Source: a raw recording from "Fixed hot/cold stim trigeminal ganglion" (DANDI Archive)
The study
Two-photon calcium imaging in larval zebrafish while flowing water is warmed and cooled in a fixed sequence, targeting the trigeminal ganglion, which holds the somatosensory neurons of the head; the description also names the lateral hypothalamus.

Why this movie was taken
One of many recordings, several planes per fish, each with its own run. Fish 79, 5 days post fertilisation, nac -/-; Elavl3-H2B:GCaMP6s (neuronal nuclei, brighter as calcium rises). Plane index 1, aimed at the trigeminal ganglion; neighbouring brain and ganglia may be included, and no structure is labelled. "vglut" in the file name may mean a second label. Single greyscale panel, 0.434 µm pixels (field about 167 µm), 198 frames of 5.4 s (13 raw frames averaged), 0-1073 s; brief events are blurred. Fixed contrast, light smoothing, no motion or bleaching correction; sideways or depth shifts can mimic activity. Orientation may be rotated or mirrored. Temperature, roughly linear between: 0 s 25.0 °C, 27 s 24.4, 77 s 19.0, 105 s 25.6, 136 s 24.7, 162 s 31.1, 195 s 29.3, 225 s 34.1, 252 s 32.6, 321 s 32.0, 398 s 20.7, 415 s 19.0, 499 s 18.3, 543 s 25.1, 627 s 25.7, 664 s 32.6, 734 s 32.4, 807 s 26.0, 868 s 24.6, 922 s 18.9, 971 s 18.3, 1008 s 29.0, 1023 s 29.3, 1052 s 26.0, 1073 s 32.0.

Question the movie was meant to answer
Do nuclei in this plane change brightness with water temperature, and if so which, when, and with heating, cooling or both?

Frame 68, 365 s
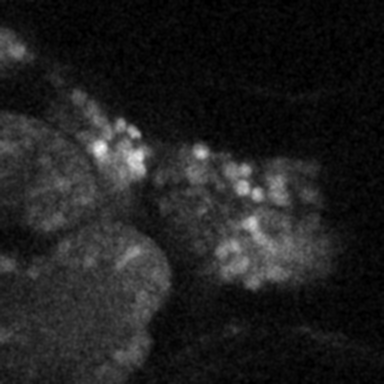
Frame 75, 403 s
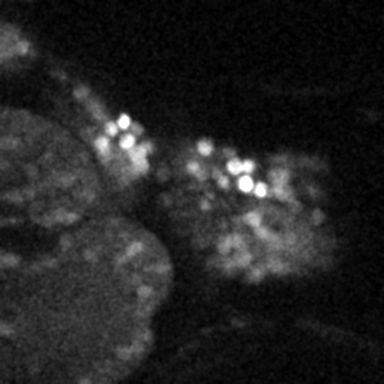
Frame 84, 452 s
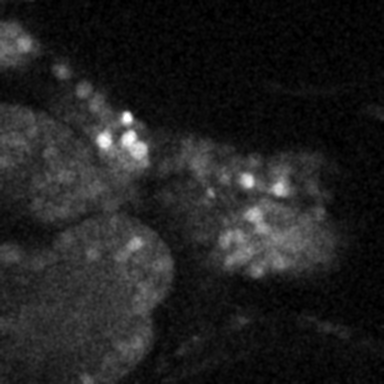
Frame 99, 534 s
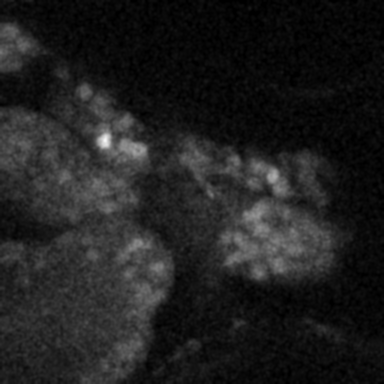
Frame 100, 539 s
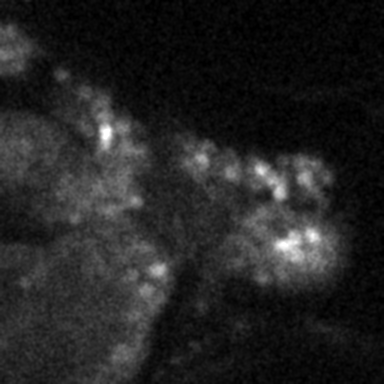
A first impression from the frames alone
One neuron responds when cooling begins from warm water and goes quiet in settled cold. Seen: a nucleus is dim on the 32 °C plateau, bright by 327-332 s when the water has dropped about 1 °C, and faded by about 436 s although the water is still cold. It brightens again at 752-795 s (about 31-27 °C), is nearly lost by 822-839 s once cooling stops near 25 °C, and returns at 893-915 s. Its small position changes match the shift of the whole tissue, which supports one cell. Inference: it signals falling temperature, or release from warm-driven inhibition, rather than a cold threshold. Unexplained: on the last ramp it starts only after a further 2-3 °C of cooling, so the starting temperature or recent adaptation seems to set its threshold. Zebrafish are reported to lack TRPM8, so the transducer is open.

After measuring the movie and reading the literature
A fish head neuron signals cooling, not cold
In one larval zebrafish, one nerve cell outside the brain lights up during three long falls in water temperature and goes quiet within about a minute once the temperature settles, but it barely responds to an almost identical fall at the start of the recording, for reasons this movie cannot settle.

The test that matters most came out against the fullest reading. With the opening descent held out, every dynamic model checked predicted about 0.4 where 0.10-0.14 was seen. What makes this cell answer some descents and not others is therefore unknown.

What is seen is narrower and sound. The nucleus at the brain-side end of the lateral strip is dim on the 32 °C plateau, bright within 6-10 s of the first descent, and near baseline about 30 s after cooling stops, although the water stays at 18-19 °C. It responds again from 32 °C and from 24.6 °C and is silent in the 25 °C hold. That is 3 strong responses to 7 cooling episodes, in each of two runs. The opening ramp is weak in both (0.11), and a 29-to-26 °C descent near the end gives almost nothing in plane 0, even in frames where the nucleus should be in view.

Could imaging have produced it? Depth swings with temperature, so this was a real danger. At matched depth the main movie is about three to seven times brighter during cooling, in 4 of 4 bins. In the steadier plane 0 it is brighter in 4 of 5; the fifth reverses, with four non-cooling frames, consistent with plane 0 staying bright for about 19 s after cooling stops. Focus probably sharpens the apparent onset. Averaging to 5.4 s blurs timing and adds to the slow indicator, but cannot create responses of tens of seconds. Plane-0 peaks are clipped, so ratios there are lower limits. Lateral position is stable; two stacked nuclei remain possible.

An absolute cold threshold is excluded; rate or high-pass signals do much better, and a slow warm-history term fits best overall (2.66 against 3.55-3.78 held-out error), though not on ramp 3. Warm history, starting state, release from inhibition and being the first stimulus remain tangled. Weak opening responses occur in 11 of 41 cooling detections in this fish (this nucleus twice) and 0 of 3 in two others.

The strict profile was found in 3 of 333 ROIs in this fish, probably two nuclei, and 0 of 191 in two others with few cooling cells. The claim covers one nucleus in one fish. Its trigeminal identity is inferred from position.

Mouse cool fibres already adapt to background and code change (PMC7272120). A review describes zebrafish innocuous thermal afferents as non-adapting over tens of seconds, citing a heat study I could not open. A fading cooling response in zebrafish is a new case of a known kind; the unequal answer to matched descents is a lead for an experiment with randomised, identical descents.

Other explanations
1) Depth or focus artefact. FOR: depth follows temperature; one of five plane-0 bins reverses, which fits the slow decay after cooling ends. AGAINST: 4 of 4 main-movie bins and 4 of 5 plane-0 bins favour cooling, by about 3-7 times in the main movie. 0.05 as the whole cause; it does shape the onset. 2) Two stacked nuclei. FOR: plane 0 rises and falls later than plane 1; correlation between runs is 0.76, not 1. AGAINST: stable centroid and width. 0.2. 3) Plain rate detector. FOR: R2 0.76 in plane 0. AGAINST: predicts about 0.4 for the opening ramp where about 0.1 is seen, and over-predicts 1025-1060 s. 0.1. 4) Absolute-cold threshold. AGAINST: dark at 18 °C, bright at 31 °C, fails the fits. <0.02. 5) Release from warm-driven inhibition or rebound. FOR: all 3 strong responses come within a few minutes of a 32 °C plateau and the weak opening ramp does not; not separable from warm sensitisation here. AGAINST: silence in the 25 °C hold, then return in ramp 3. 0.15. 6) First-stimulus effect of each run instead of missing warmth. FOR: the opening ramp is the only descent before any warming. AGAINST: the poor response at 1025-1060 s comes late in the run. 0.25 for the weak opening response.

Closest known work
Nearest opened: PMC7272120 (passages; mouse forepaw C-fibres). Ongoing-active cool fibres fire similarly at 32 and 22 °C baselines, so they adapt to background and code magnitude of change. Same: adaptation and a relative cooling code. Differs: mammal, fast 10 °C steps, and similar responses to cooling from 32 and 22 °C, where here two near-identical descents differ about five-fold. PMC11105118 (opened; review): mammalian innocuous cool neurons are fast-adapting; zebrafish sensory neurons for innocuous thermal stimuli are called non-adapting over tens of seconds, citing a heat study (Haesemeyer 2018, PMC5985529, not in the open collection, a check, so not checked); TRPM8 appears absent from fish genomes. PMC7153793 (not opened): a review of PI(4,5)P2 in TRPM8 adaptation. Left as new: a zebrafish example of a cooling response that fades in settled cold, and its unequal response to matched descents.

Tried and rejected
Depth as the whole cause; identity swap (not fully excluded); absolute-temperature threshold. Is the weak opening response special to this cell? Not special: 11 of 41 cooling detections in fish 79 have a baseline-subtracted first/third ratio below 0.3 (4 of 13, 3 of 9, 4 of 14, 0 of 5 in planes 0-3, this nucleus counted twice); 20 of 41 are at 0.7 or more; 0 of 3 in the other fish are below 0.3. These ROIs were not separately depth-matched or sorted by structure. Not general, either. Fits are descriptive; frames are autocorrelated, so no P values.

